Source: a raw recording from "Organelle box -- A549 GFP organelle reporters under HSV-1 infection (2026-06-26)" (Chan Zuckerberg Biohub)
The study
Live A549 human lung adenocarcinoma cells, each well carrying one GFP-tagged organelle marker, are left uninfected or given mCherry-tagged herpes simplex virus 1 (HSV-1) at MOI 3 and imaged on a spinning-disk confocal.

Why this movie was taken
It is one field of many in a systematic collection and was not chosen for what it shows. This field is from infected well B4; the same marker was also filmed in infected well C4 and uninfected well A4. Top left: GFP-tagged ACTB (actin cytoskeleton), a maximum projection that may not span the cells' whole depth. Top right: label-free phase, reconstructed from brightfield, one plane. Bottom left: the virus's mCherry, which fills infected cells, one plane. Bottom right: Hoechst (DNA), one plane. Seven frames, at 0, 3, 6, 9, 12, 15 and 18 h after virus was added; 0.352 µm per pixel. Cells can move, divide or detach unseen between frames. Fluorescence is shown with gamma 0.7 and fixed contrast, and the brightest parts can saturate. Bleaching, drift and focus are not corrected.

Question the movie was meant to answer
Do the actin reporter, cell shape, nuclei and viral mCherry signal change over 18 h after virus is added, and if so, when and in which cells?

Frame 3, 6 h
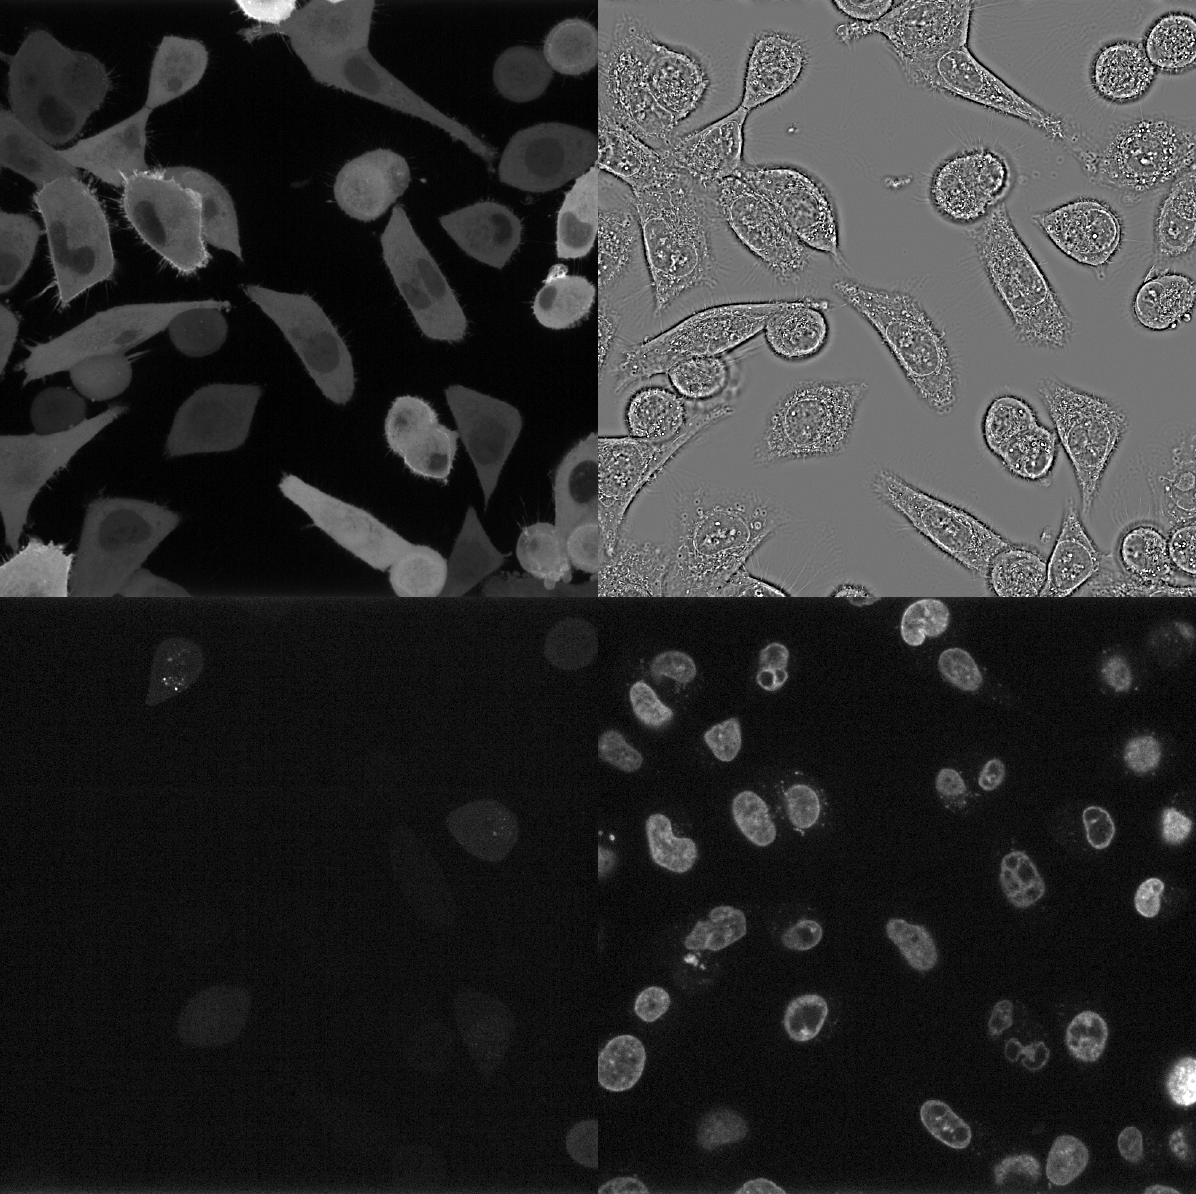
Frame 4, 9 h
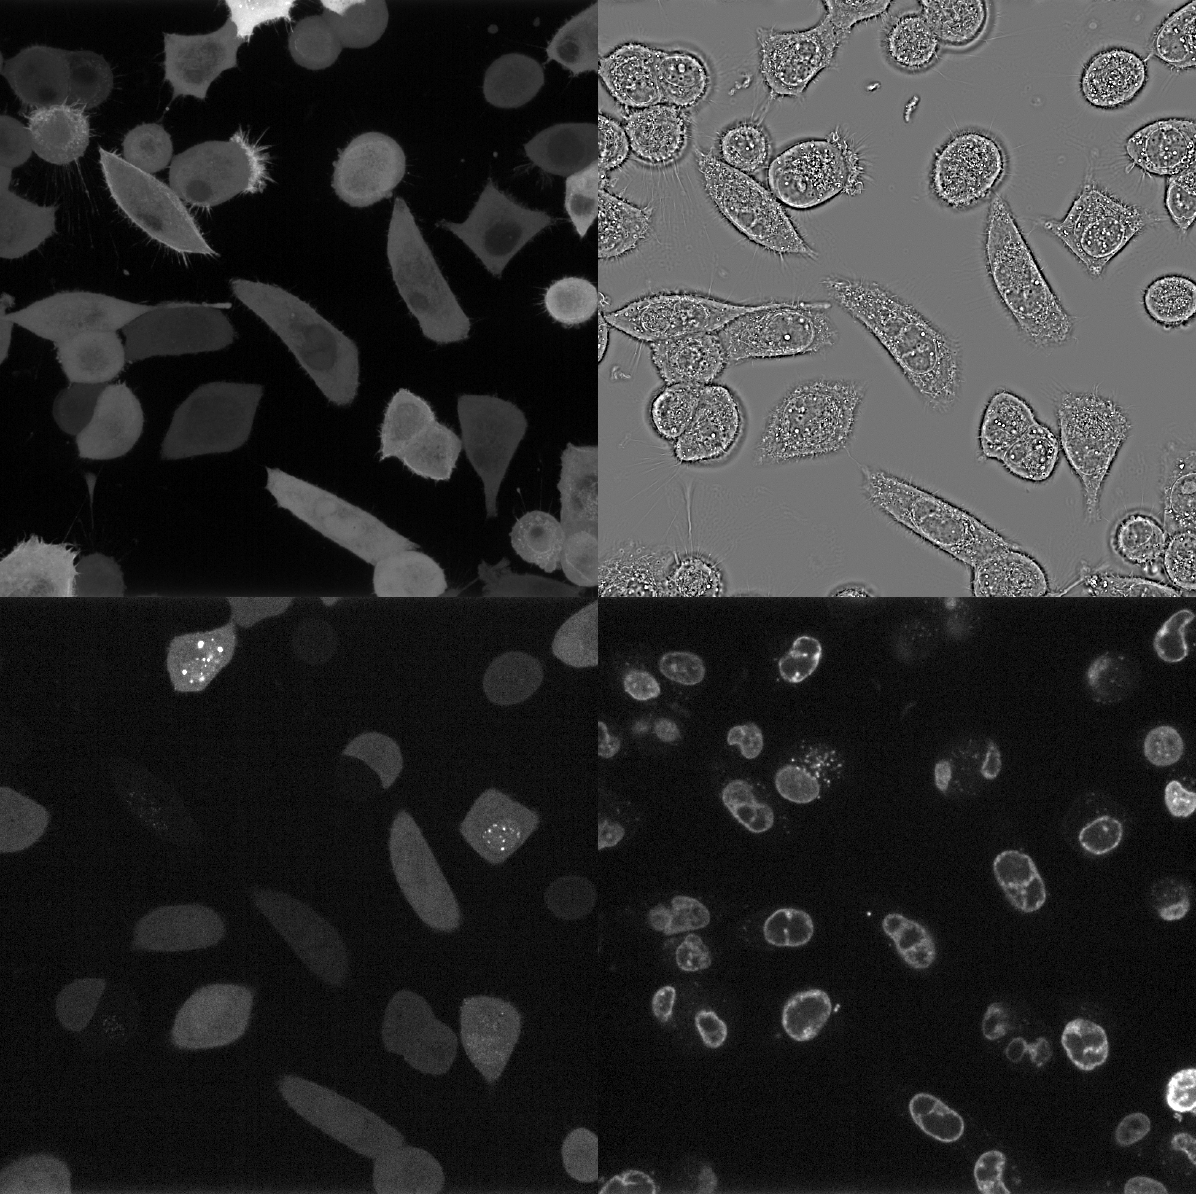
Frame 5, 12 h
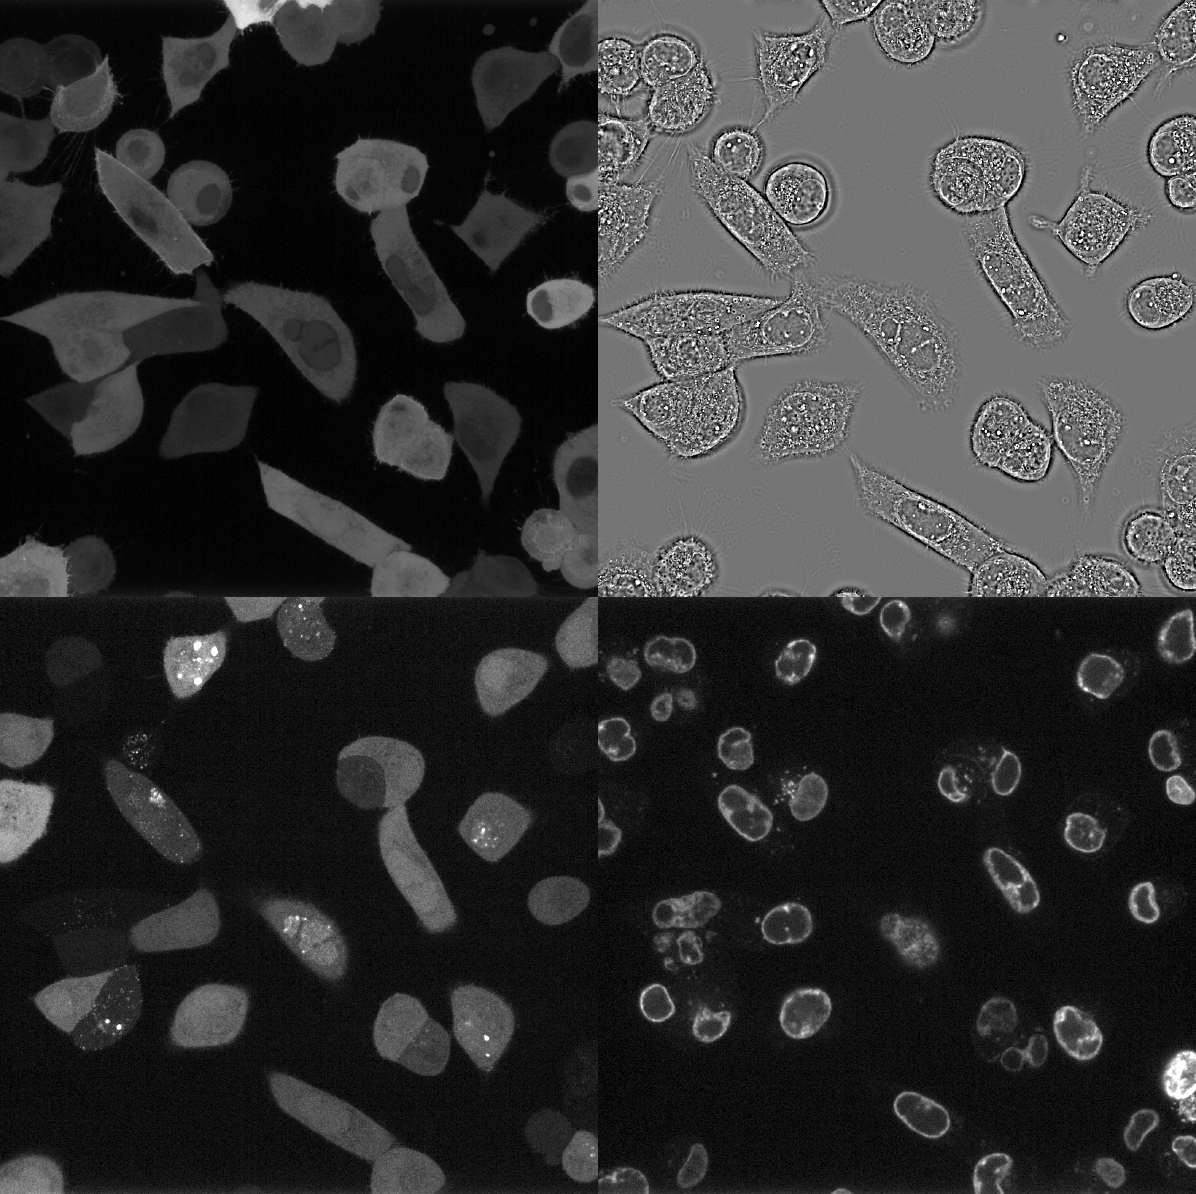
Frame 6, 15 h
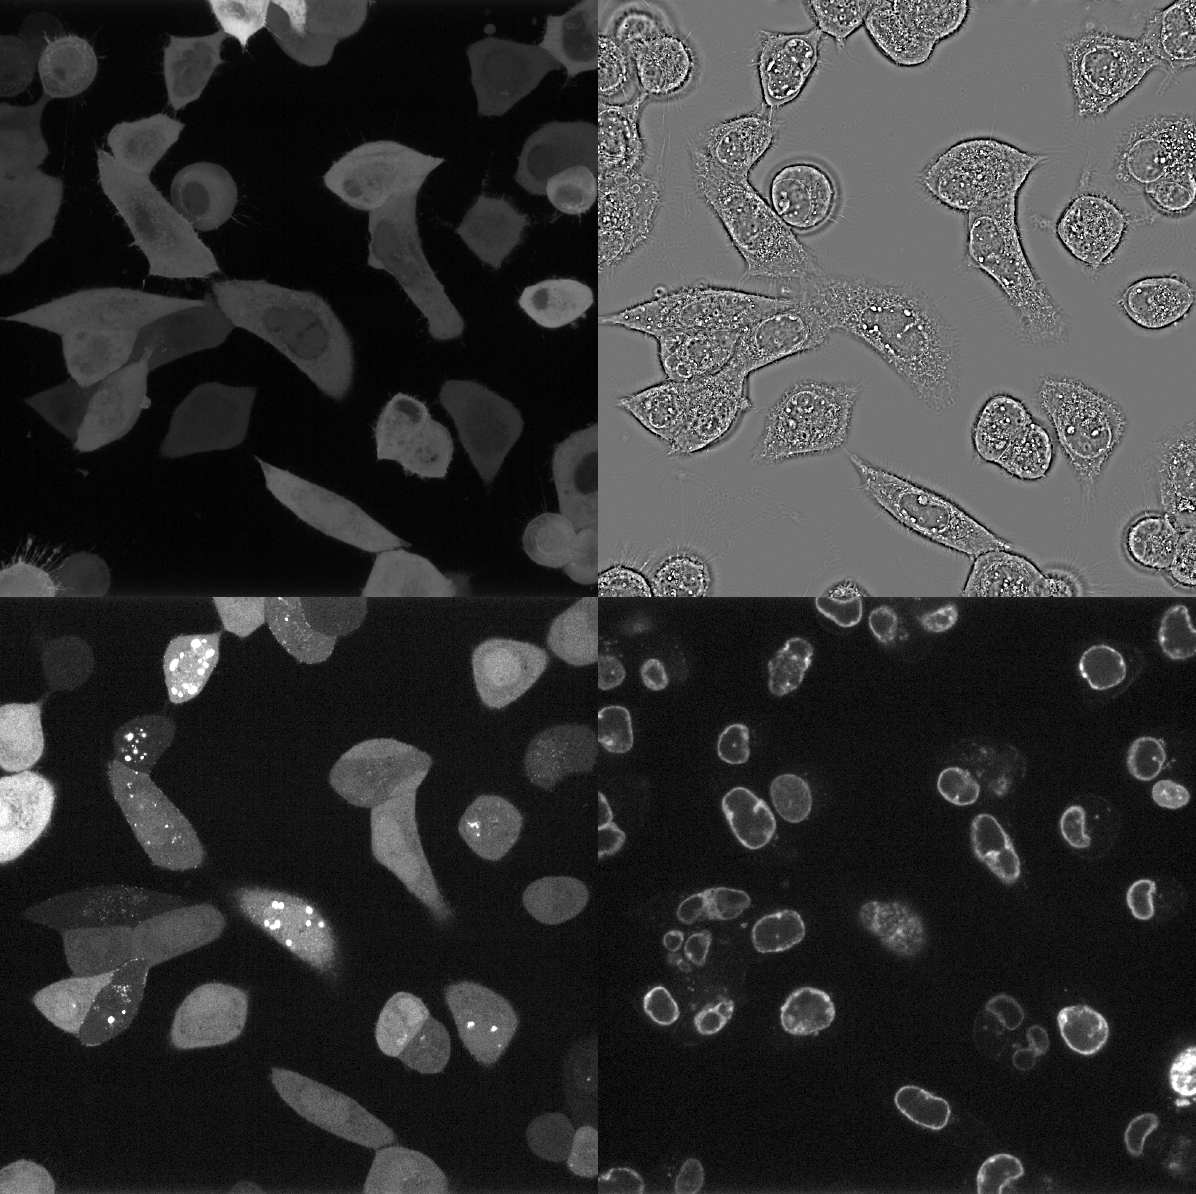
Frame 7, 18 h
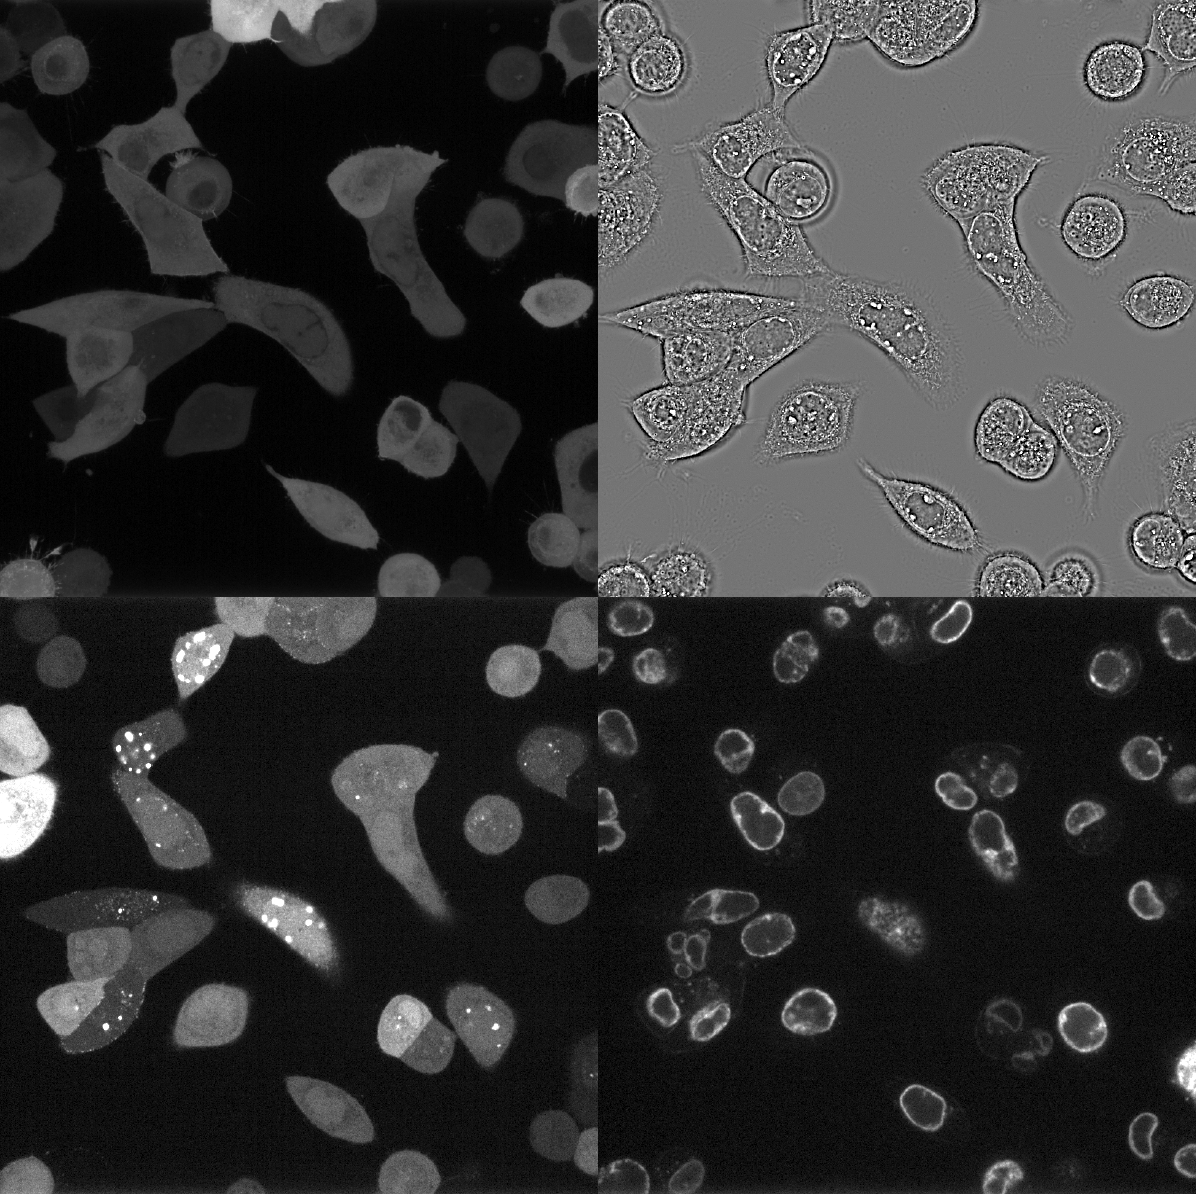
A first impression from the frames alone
Several rounded cells re-spread in the same interval in which their viral mCherry rises. Seen: at least four cells flatten or broaden as mCherry rises, while the round mCherry-dark neighbour in the upper island stays round. This reverses the expected order in which more infection means more rounding. Established: HSV-1 pUL7 and pUL51 stabilize focal adhesions and delay rounding. Inference: passing into later viral gene expression may restore adhesion after an early contraction. Independent recovery over the same hours would look alike, and flattening should dilute rather than raise single-plane signal, so the rise is unlikely to be purely geometric. Bright round edge cells at 6 h show the coupling is not universal.

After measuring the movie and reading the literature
Infected cells round up, then some flatten again
Some lung cells in wells given herpes simplex virus round up and later flatten again while their viral signal rises, but rounded cells that stayed round brightened about as often (23 of 31 against 9 of 12), so the two changes are not shown to be linked.

The tests that would settle cause (dense imaging aligned to onset, mutant or replication-blocked virus, an adhesion marker) do not exist here, and the one test the movies allow came out against the claim. Of 12 eye-checked re-spreading events, 9 brightened; of 31 cell-intervals that did not re-spread, 23 brightened (permutation p = 0.66). The automatic version, over three intervals, gave p = 0.25.

The shape change is real. Cells in infected fields contract early: actin-reporter area per nucleus in the main field falls from 972 to 593 um2 by 6 h, with similar falls in two other infected fields, while the one uninfected field measured this way stays at 1150-1340 um2. About 19-36% of scorable infected cells have the deep phase rim of a tall round cell at 6 h, and none in two controls at that time. Some then flatten. All four named cells do so as mCherry rises, and the dark neighbour stays round and dark. Clear re-spreading was counted in all four infected fields: 4/8, 5/11, 1/15 and 2/9 cell-intervals.

But signal rises across much of the field in those hours (lit area 0.18 to 0.80, 6 to 15 h), so coincidence is expected. Three of the four named cells were already lit before the flattening interval. Cell B switched on while round, flattened one interval later, and was round again at 18 h while bright. Three of 12 re-spreaders did not brighten.

Evidence for a link also exists. Lenient, unblinded scoring gives p = 0.007 for total mCherry, which is partly circular with area, and p = 0.03 for dark cells not re-spreading (0/7 v 18/36). Strict scoring gives 0.23 and 0.16. One cell flattened later at 0.015, below the dark cut-off. Power for a doubled rise was 0.42. A modest or permissive link is open.

Could the data format create this? GFP is a maximum projection, so overlap can distort outlines of touching cells such as pair D; phase, one plane, shows the same flattening in separated cell B. Single-plane mCherry makes totals unreliable. Three-hour frames hide order within an interval, so 'same interval' is weak evidence of coupling.

No paper accompanies the record. The nearest opened paper, PMC5425256, shows contraction then respreading with vaccinia. Passages read on HSV-1 report rounding (PMC7948757) or its delay by pUL7-pUL51 (PMC5215335), not recovery. What remains is a descriptive new case of a known kind, with the mechanism untested.

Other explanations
1. Later viral gene expression actively restores adhesion (first reader; e.g. pUL7-pUL51): about 10%. For: lenient results above; known focal-adhesion role. Against: 9/12 v 23/31; B re-rounds at high mCherry. Mechanism untested.
2. Permissive link (a cell must be expressing virus to re-spread): about 10%. For: 0/7 eye-checked dark cell-intervals at 6-12 h, plus the dark neighbour. Against: p = 0.16 strict; one B_4_6 cell flattened at 12-15 h at only 0.015, below the dark cut-off; one dark automatic re-spread call in C_4_2 at 12-15 h was not checked by eye.
3. Geometry or focus creates the mCherry rise: under 5% as the main cause. Against: stayers rise equally, and rises are several-fold. Limits totals.
4. Mitotic rounding and re-attachment: under 5% for the named cells. Against: no condensed chromosomes or daughters seen.
5. Overlap or tracking error: possible for D and clumps; unlikely for B, which is well separated, and for A, whose GFP level differs from its neighbour.

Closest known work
Nearest: PMC5425256 (opened). Vaccinia makes HeLa cells contract, maximal near 3 h 40 min, then respread as viral F11 is lost. Same: contraction then respreading in live infected cells. Differs: poxvirus, gene, cell line, timing. Left as new: only that some A549 cells in HSV-1 wells do the same at 6-15 h; cause untested.
PMC5215335 (opened): HSV-1 pUL7-pUL51 at focal adhesions; mutants round faster. Passages read describe delayed rounding, not recovery.
PMC7948757 (opened): HSV-1 cells start rounding in stage 3 and are round in stage 4; no re-spreading in passages read.
PMC6249643 (opened): HSV-1 CPE in HeLa from 8-10 h; volume oscillation in vaccinia but not HSV-1; cites early rounding and late flattening for vaccinia.
PMC5676043 (opened), PMC5671993 (opened): single-cell timing of HSV-1 expression; no shape recovery in passages read.
PMC13431605 (abstract only): US3 drives F-actin remodelling.

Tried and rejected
Form factor as roundness failed: it scored almost no round cells where they are obvious. Phase halo plus opened-mask area recovered A and B, but the automatic screen did not capture C and D as events, nor the dark neighbour, so its sensitivity is partial. False automatic re-spread calls (a still-round cell in C_4_10, one in C_4_2) were removed by eye; 12-15 h calls were not eye-checked as a set. Watershed median area is noisy: control A_4_7 gave 750 and 647 um2 at 0 and 3 h, overlapping infected fields then, and separated from them only later (806-1083 v 359-574 um2 from 9 h). Spearman tests of mCherry rise against halo drop or area change were all non-significant. The last search returned nothing because the quota was spent.

